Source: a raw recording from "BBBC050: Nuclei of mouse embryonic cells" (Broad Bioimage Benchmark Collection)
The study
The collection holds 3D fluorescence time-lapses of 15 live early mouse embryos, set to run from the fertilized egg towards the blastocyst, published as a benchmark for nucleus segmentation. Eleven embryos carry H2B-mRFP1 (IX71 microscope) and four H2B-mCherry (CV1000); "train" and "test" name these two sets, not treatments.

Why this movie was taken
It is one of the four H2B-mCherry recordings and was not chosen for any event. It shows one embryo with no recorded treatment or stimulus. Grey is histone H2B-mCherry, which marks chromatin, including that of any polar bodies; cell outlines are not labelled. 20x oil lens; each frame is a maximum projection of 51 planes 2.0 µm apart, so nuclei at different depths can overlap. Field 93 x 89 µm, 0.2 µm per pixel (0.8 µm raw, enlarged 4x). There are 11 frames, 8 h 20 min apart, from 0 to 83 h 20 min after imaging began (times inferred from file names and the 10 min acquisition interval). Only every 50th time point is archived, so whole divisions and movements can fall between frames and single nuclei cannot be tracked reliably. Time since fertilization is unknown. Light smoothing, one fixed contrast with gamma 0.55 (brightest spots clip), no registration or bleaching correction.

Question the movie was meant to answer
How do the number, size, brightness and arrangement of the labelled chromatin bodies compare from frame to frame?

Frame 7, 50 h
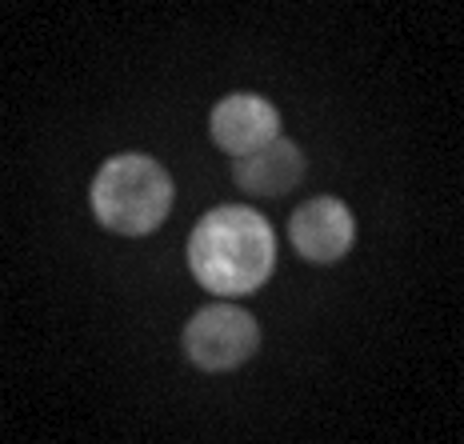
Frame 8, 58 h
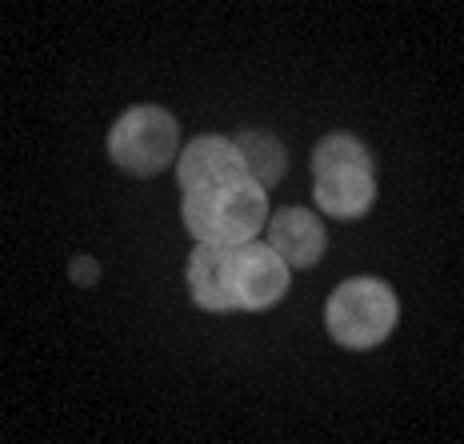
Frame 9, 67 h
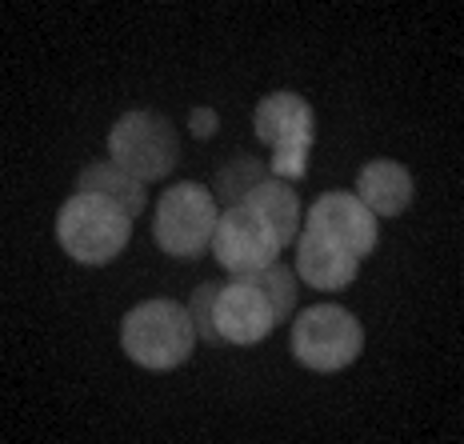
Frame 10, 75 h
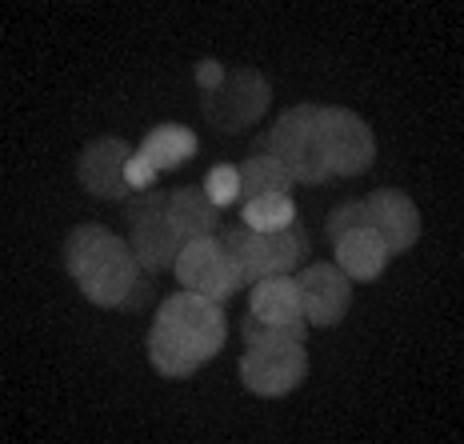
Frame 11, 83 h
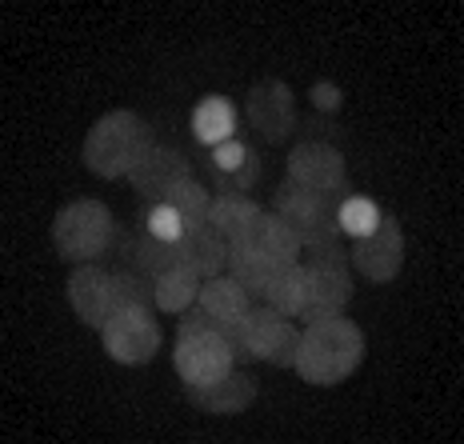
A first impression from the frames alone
The compact bodies keep the same number and rough size classes over 8 h, and one pair may be the same pair. Seen: each frame has four compact bright bodies, roughly two larger and two smaller. At 75 h the larger ones are elongated; at 83 h all are rounder. If the embryo is turned about its centre by the angle that the probable polar body moved (roughly 40 degrees by eye), the touching pair of 75 h lands near the touching pair of 83 h, although the large and small members do not keep their order. The other two bodies fit less well and would also have to move apart. Known: telophase chromatin decondenses well within 8 h. Inference: at least one pair may have persisted and rounded up, as expected of a failed division, mitotic arrest or pyknosis, rather than two unrelated sets of dividing cells. Two independent snapshots with a fresh set of four remain possible.

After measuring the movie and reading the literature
Four condensed nuclei seen twice; identity unproven
One mouse embryo shows four small, bright, condensed nuclei in each of two snapshots 8 hours apart, but whether any of them are the same nuclei, and whether they are dying, stuck or simply dividing, cannot be settled from these snapshots.

The description is accurate. In this one untreated embryo, frames 10 and 11 (75 and 83 h) each contain four compact, bright, unsaturated chromatin bodies, roughly two larger and two smaller at both times, and the larger ones become rounder. The reader's 40-degree turn is also right: the probable polar body moved 42.8 degrees about the embryo centre.

What it means cannot be decided. The test that would settle it, following the bodies through the 10-minute 3D stacks, cannot be run, and there is no death or mitosis marker. Turning by the polar-body angle brings the pair's midpoint 1.1 um from the later pair, but with a 3 um uncertainty in the centre the median miss is 4.0 um and the chance probability runs from 0.001 to 0.07; the match was also suggested by the same data. The pair's axis misses by about 62 degrees, the other two bodies by 17 and 21 um, and over all four bodies with any angle allowed the match is what chance gives (P=0.51). Ordinary nuclei give no independent support for the turn. Total H2B proxy is nearly equal (35.2, 36.6) but the pair's members diverge.

Whether the bodies are dividing is open too. The small member of the 83 h pair has no equal-signal partner in any pairing (2.1-2.6 fold), so those four are not simply two complete telophase pairs. This is one body, measured in projection, where tilt and overlap matter. At 75 h one pairing is equal and 13.6 um apart, as telophase sisters could be, and one body is cup-shaped. The single telophase-like control pair (Emb1, 33 h) is equal but neither parallel nor close, so orientation and distance cannot be used against division. Inference: some 83 h bodies are condensed dead or arrested nuclei, slightly more likely than not.

A constant set of four appears in none of three sibling movies. In Emb1, 2 of 4 compact bodies recur within about 1 um after the same interval (P=0.0018), in an embryo that moved little; the other two do not. This makes lasting condensation plausible, but two events in the same places remain possible.

The source-paper passages read do not discuss such nuclei. Condensed apoptotic nuclei, some persisting through preimplantation, are described in mouse blastocysts (PMC8085119), and live apoptosis and engulfment have been followed (PMC4820631). Projection cannot create the bright bodies, but could create the apparent touching and part of the size differences. What remains is an accurate description of a familiar kind of event.

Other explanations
1. Two unrelated sets of dividing cells (about 35-40%). For: nuclei keep multiplying, a metaphase-like bar is seen at 67 h, cup-shaped body and equal 75 h pairing, non-parallel control telophase. Against: an unmatched small body at 83 h.
2. A mix: telophase at 75 h and death or arrest at 83 h, or different dying cells each time (overlaps with the best reading; about 30%). For: two of four bodies do not fit the rotation. Against: nothing decisive.
3. The same four bodies (about 15%). For: same number, proxy sum within 4%. Against: RMS 13.7 um, free-angle P=0.51, pair members diverge (9.1+6.1 to 12.5+4.5).
4. Display or acquisition artefact (below 2%) for the existence of the bodies: no saturation, constant background (0.0014), frames not repeated. Projection could still create the 'touching' of either pair and part of the size classes.
Cytoplasmic haze as a mitosis sign did not discriminate.

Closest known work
Nearest: PMC8085119 (opened, passages): fixed mouse blastocysts, 772 dead cells in 168 embryos, condensed nuclei mostly TUNEL-positive; states that some dead cells persist throughout preimplantation while others are engulfed. Same: small intensely labelled condensed nuclei in embryos. Differs: fixed, blastocyst stage, death markers, no tracking. Left as new: only two unmarked snapshots at an earlier, morula-like stage; no new mechanism.
PMC4820631 (opened, passages): live apoptosis and engulfment in mouse blastocyst chimeras, 19.5% of control ICM cells; later stage, reversine-treated partners.
PMC7290028 (opened, passages): live nuclear condensation, apoptotic bodies, debris removal; peri-implantation.
PMC6972754 (opened, one passage): H2B-mCherry live imaging of mouse embryos with segregation errors; leaves the fate of each blastomere (e.g. dead) to future work.
PMC10965688 (opened, passages): mitosis in 2-cell mouse embryos 63.2 +/- 23.9 control, 293.1 +/- 145.5 with nocodazole (printed with % signs, read here as minutes), low-dose arrest up to 10 h; earlier stage, drug-induced.
PMC5945782 (opened, passages): bovine H2B imaging; no match. PMC3123354 (not opened): spindle checkpoint in mouse preimplantation embryos.

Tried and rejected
Rigid-rotation matching of all four bodies: P=0.078 at the polar-body angle, 0.51 with free angle. Interphase registration for an independent turn: ambiguous. H2B proxy as identity tag: sum conserved, pair members not. Parallelism and distance as arguments against telophase: dropped, because the Emb1 control fails them too. Equal-signal partner test: one 75 h pairing passes, the small 83 h body fails. Cytoplasmic haze: does not discriminate. Origin of the 75 h pair in the 67 h metaphase-like bar: not testable, frames 9-10 do not register convincingly.

